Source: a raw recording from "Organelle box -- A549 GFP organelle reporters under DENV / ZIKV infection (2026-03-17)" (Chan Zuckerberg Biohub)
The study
Live A549 human lung adenocarcinoma cells, each well carrying one GFP-tagged organelle marker, were imaged in 3D on a spinning-disk confocal every 6 h, uninfected (two replicate wells) or infected with Dengue or Zika virus. The collection allows one marker to be compared across conditions; for this marker, uninfected (wells A4, B4) and Dengue (well C4) fields are listed.

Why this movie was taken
It is one uninfected control field, from well B4, not chosen for what it shows. Left: GFP-tagged SLC3A2, a plasma membrane marker, as a maximum projection that may not span the whole cell depth. Right: label-free phase, one plane. Five frames at 0, 6, 12, 18 and 24 h after the first frame; 0.353 µm per pixel, each panel about 210 µm wide. Fluorescence is reduced in size, shown with gamma 0.7 and fixed contrast; the brightest parts can saturate. There is no correction for bleaching, drift or focus. Cells can move, divide or detach unseen between frames. Fields of one well may overlap and are not independent replicates.

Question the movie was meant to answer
Without virus, do the SLC3A2 signal, cell shape and cell coverage change over 24 h, and if so how?

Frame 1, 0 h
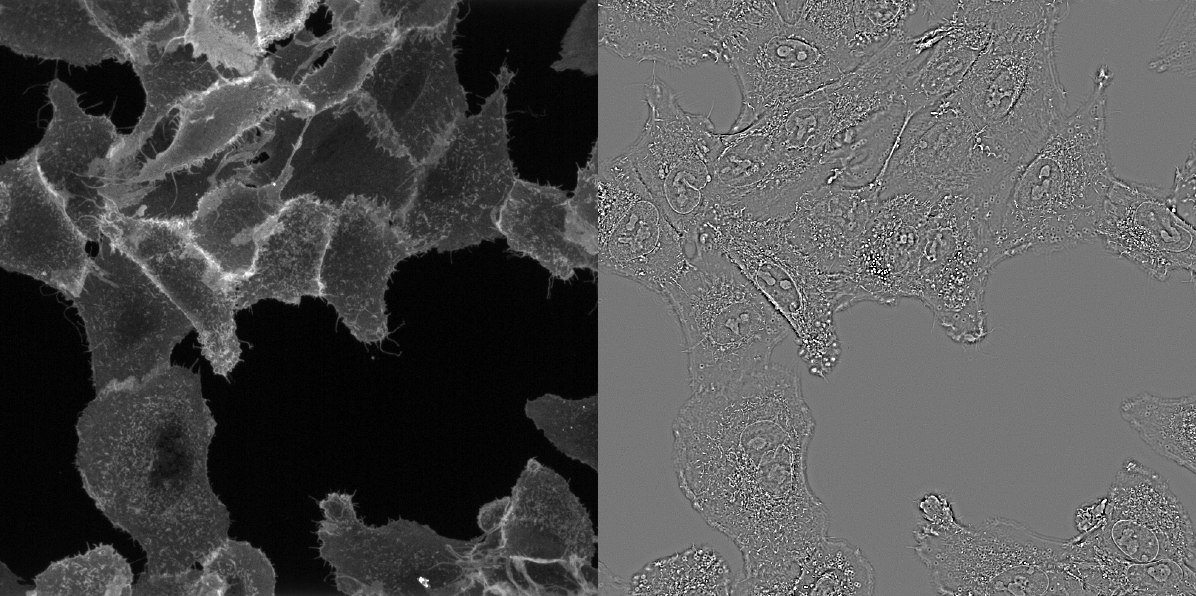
These A549 lung adenocarcinoma cells carry GFP on SLC3A2 (CD98 heavy chain), a single-pass glycoprotein. From other work, it partners with light chains such as LAT1 to bring amino-acid exchangers to the cell surface, and it also binds β-integrins, linking nutrient uptake to adhesion (PMC10562705). This uninfected field asks how the marker, cell shape and coverage drift over 24 h without virus, the baseline for judging Dengue-infected cells.

The cells are now spread, adherent and subconfluent: a crowded island and a few smaller groups border bare substrate, about 38% of the field, that they could still migrate or divide into. Phase shows mostly flat interphase cells, with nucleoli in large nuclei and granular cytoplasm; no clearly rounded mitotic cell is visible. The large lower cell holds two partly overlapping nuclei with no SLC3A2 border between them, so it is probably binucleate.

SLC3A2 outlines the whole surface, including fine filopodia or retraction fibres at free edges and dots and short ridges on the cell tops, probably microvilli and small folds. It is brightest along cell borders, where two membranes meet, overlap or stand upright and so add up in projection; local enrichment is possible but not shown. Neighbours extend thin sheets and fibres over one another, and one tapered cell ends in a heavily folded tip, perhaps a retracting tail. The dim centre of the large lower cell lies over its nuclei, where the upper membrane may be lifted out of the projected depth.

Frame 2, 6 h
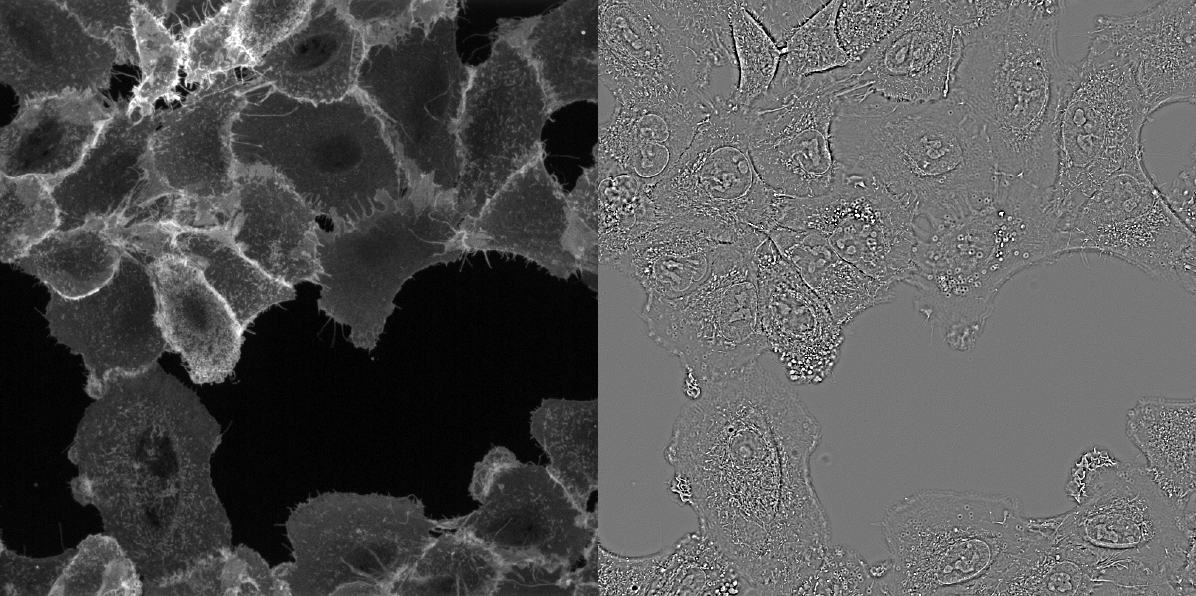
The cells have kept migrating and spreading without virus, and bare substrate has fallen from about 38% to 28% of the field. Cells now occupy most of the patches that flanked the upper island, while the large lower gap stays mostly open. Neighbours in the island have rearranged so much that few identities are certain over 6 h. The large lower cell has hardly moved, but its two nuclei seem to have drawn apart: one is clear, and a second dim patch in SLC3A2 lies over a faint outline nearer the bottom group.

SLC3A2 still marks the surface, and its brightness follows cell shape. Compact, sharp-edged cells at the top are bright, whereas broad, flat cells are dim. That probably reflects how much folded membrane stacks up in projection more than a change in SLC3A2 amount, though expression may differ between cells. Two of these bright cells touch at a narrow point and trail fibres across small gaps; they could be daughters respreading after an unseen division, or neighbours contracting away from the substrate.

The tapered cell at the island's lower edge, if it is the same one, is now a plumper oval covered in dense microvilli or folds, as if shortening left surplus membrane. In the bottom group, a cell that had a knobbly tip now has a broad, smooth front, consistent with tail retraction. No rounded mitotic cell is visible, but a division between frames would be missed.

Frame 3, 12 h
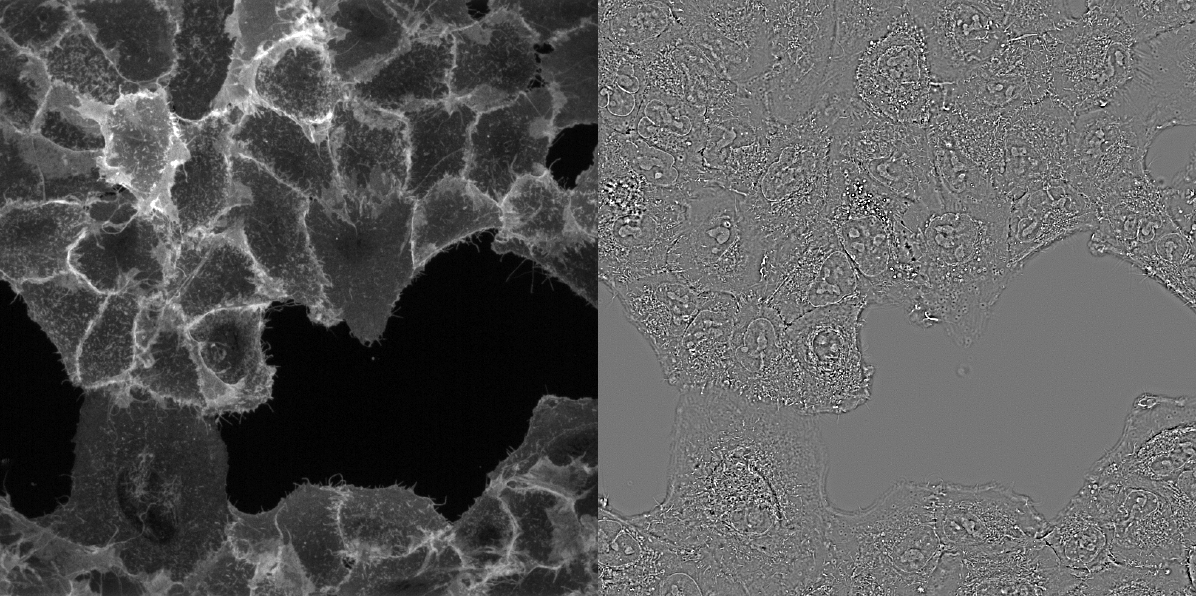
The uninfected cells are packing together as they fill the remaining space. The island has closed most of its small internal gaps, and its cells now look smaller and more polygonal. At its lower edge, several cells crowd where two or three stood at 6 h, and the bottom group has spread into broad contact with the large lower cell. The field now holds roughly 40 nuclei against about 25 at 0 h, so new cells, and not only wider spreading, are filling it; unseen divisions and entry across the open field edges could both supply them, though no mitosis is caught. The large lower cell keeps its place. The nucleus now clear in phase is the one nearer the bottom group, while its partner is hidden beneath dense granular cytoplasm.

SLC3A2 still follows the plasma membrane, with a denser border network as contacts multiply. One cell in the upper island is bright even across its finely ridged top and thin, smooth lobes. Overlap with neighbours may contribute, but this makes higher expression more plausible than shape alone. In contrast, the large lower cell has dimmed by about a third since 0 h. The densely folded cell is no longer recognisable; a flatter cell near its position, possibly the same one, carries ring-like membrane over its nuclear region, perhaps dorsal ruffles or internalised membrane.

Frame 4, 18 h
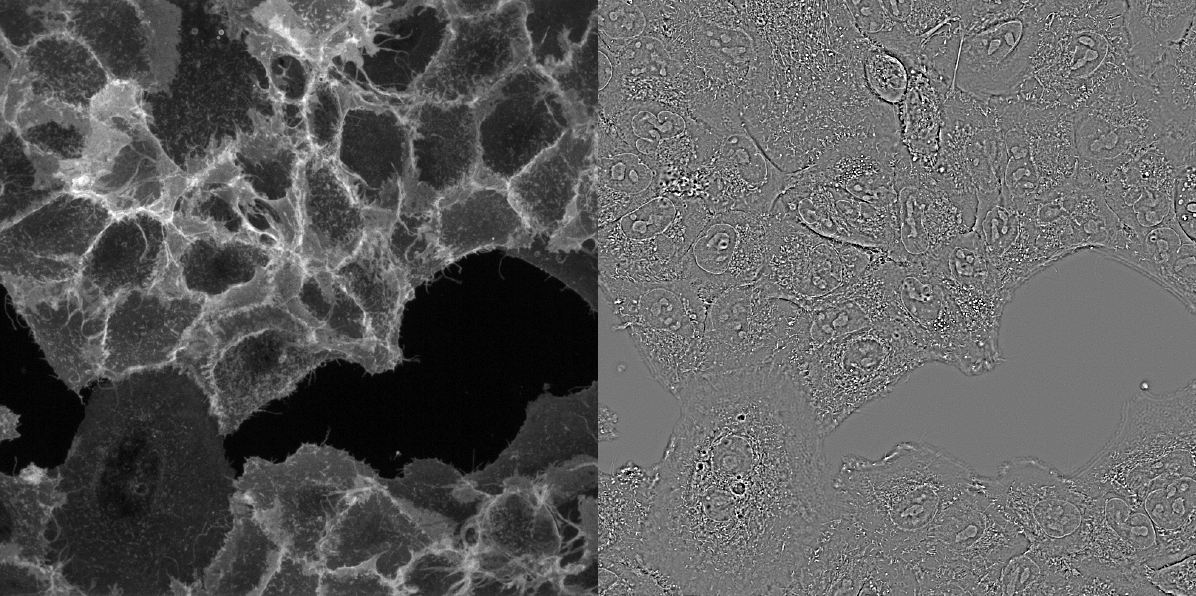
The uninfected cells are still closing space, now by advancing free edges and layering thin membrane over neighbours; bare substrate is down to about 15% of the field. The island's lower front and the bottom group have approached each other, narrowing the gap, and the small opening at the right edge has filled. The smooth, dim cell that tapered into the gap from the island's margin is no longer recognisable; a narrower tip projects nearby.

SLC3A2 remains at the surface, but many borders are now broad zones of sheets, fibres and frayed edges. Neighbours are probably crawling over and pulling away from one another, so the brighter borders largely reflect added membrane layers. Dark centres in packed cells may mean that they have grown taller than the projection.

Phase shows two small, compact, adjacent cells at the top: perhaps daughters respreading after an unseen division, or cells squeezed upward. The large lower cell has spread to about one and a half times its 0 h area, and its SLC3A2 has dimmed to about half, so much of the loss is probably the same membrane drawn out thinner over a wider cell, with fewer ridges on top. Both of its nuclei now show clearly in phase, close together. The ring-like membrane has mostly gone from the neighbouring cell, favouring transient ruffles if that cell is the same one.

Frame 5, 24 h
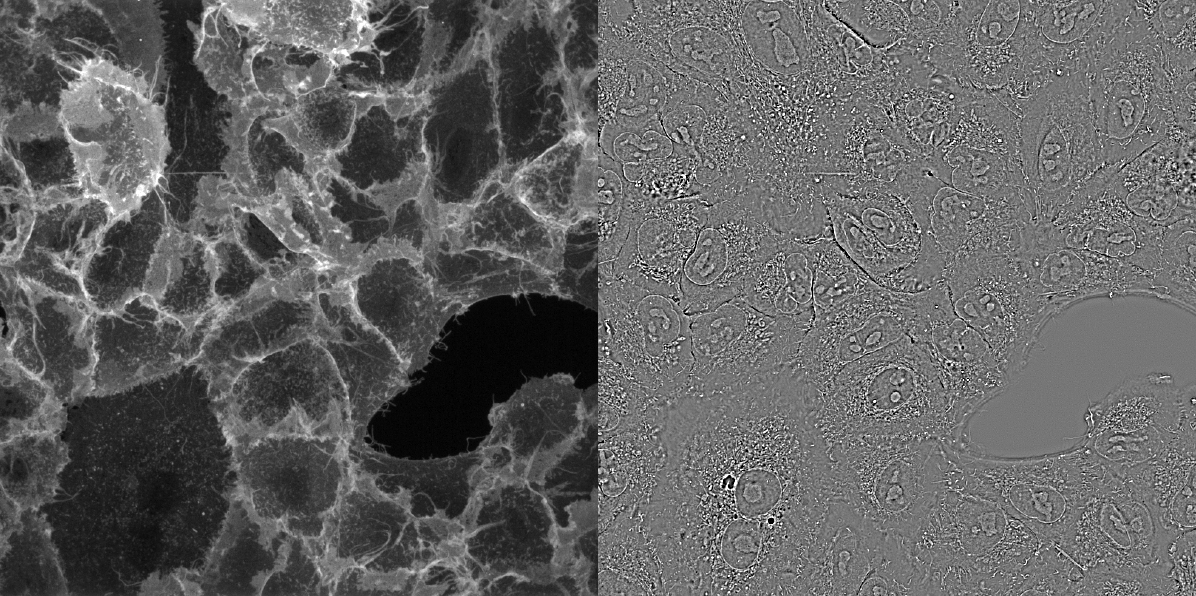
The uninfected cells have almost closed their sheet: the island and bottom group now meet, the gap beside the large lower cell at the field's edge has closed, and one main open patch remains, about 6% of the field, partly bordered by smooth, concave edges that may be under tension. Added cells must have helped, because the field now holds roughly 45 nuclei against about 25 at 0 h, and the covered area per nucleus has shrunk rather than grown. Unseen divisions probably supply many of them, with migration from outside the field also possible; crawling and spreading then bring the edges together.

SLC3A2 still marks the cell surface, but contacts remain unsettled, with sheets and fibres overlapping neighbours. In the upper island, a bright cell, perhaps the earlier bright one, is now a compact oval with radiating fibres. One straight strand reaches about 20 µm across a dim neighbour, probably a retraction fibre, though a membrane tether is possible.

The two compact cells at the top are no longer recognisable, consistent with respreading. The large lower cell shows its two nuclei most clearly now, side by side with no SLC3A2 border between them, and its dimming has levelled off.

Over 24 h without virus, coverage and packing rise while SLC3A2 stays at the surface, so Dengue comparisons need matched density.

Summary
SLC3A2 is a surface glycoprotein that, from other work, partners with amino-acid transporters and β-integrins (PMC10562705). Here it outlines how A549 cells fill their substrate without virus. At 0 h a crowded island and smaller groups of spread cells bordered bare ground, with fibres at free edges and microvillus-like texture on top. By 6 h cells had moved into patches beside the upper island and rearranged extensively. By 12 h the island's cells were more closely packed and polygonal, and the bottom group was in broad contact with the large lower cell. At 18 h the main gap narrowed and borders broadened into overlapping sheets and fibres. By 24 h island and bottom group had joined, leaving one main open patch. Nuclei in the field rose from about 25 to about 45, so added cells, by unseen division or entry from outside, filled the sheet together with migration and spreading; no mitosis was caught. SLC3A2 stayed at the surface throughout, its pattern following changing contacts, folds and overlaps, although unusually bright cells suggest expression may also vary.

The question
Partly answered. Coverage clearly rises: bare substrate falls from about 38% of the field at 0 h through 28, 22 and 15% to 6% at 24 h. Three other uninfected fields, from both wells, also filled in. Shape also changes, from spread cells with many free edges (0 h) to tighter polygons (12 h), then overlapping, fringed cells (18 and 24 h), and covered area per nucleus shrinks. SLC3A2 keeps its surface location, with no obvious shift to internal compartments, but its border network becomes denser and brighter, especially at 18–24 h. Total signal nearly doubles, mostly because more ground is covered; the median over covered ground rises only about 25% (5–35% in the other uninfected fields). This need not mean more protein per cell, because packing, stacked membrane, incomplete depth, focus and bleaching all affect brightness. The movie cannot give a division rate or, alone, a Dengue effect.

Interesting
1. The large lower cell is probably binucleate from the start: two nuclei overlap at 0 h, appear well apart at 6 h and lie side by side at 18 and 24 h, with no SLC3A2 border between them. Failed cytokinesis or cell fusion before filming could explain this. Two nuclei: confident; cause: unknown. A nuclear stain with full-depth membrane stacks, DNA content and frequent imaging would test it.

2. That cell dims to about half by 18 h, then levels off, while spreading to about one and a half times its area. Its projected signal summed over the outline falls only by about a quarter, so dilution over a wider, less ridged surface explains much of the dimming. SLC3A2 loss or a top leaving the projected depth could explain the rest. Dimming and spreading: confident; dilution as the main cause: moderate. Whole-cell integrated GFP, normalised to a general membrane dye, would separate these.

3. Packed cells keep overlapping sheets and long fibres at 18–24 h, while the remaining gap has smooth, concave edges. Contacts may stay mobile while actomyosin tension bridges the gap; in other epithelia concave edges favour purse-string closure and convex edges crawling (PMC12527913). Overlap: fairly confident; tension: speculative. Imaging actin, myosin and E-cadherin every few minutes, with laser cuts at the gap edge, would test both.

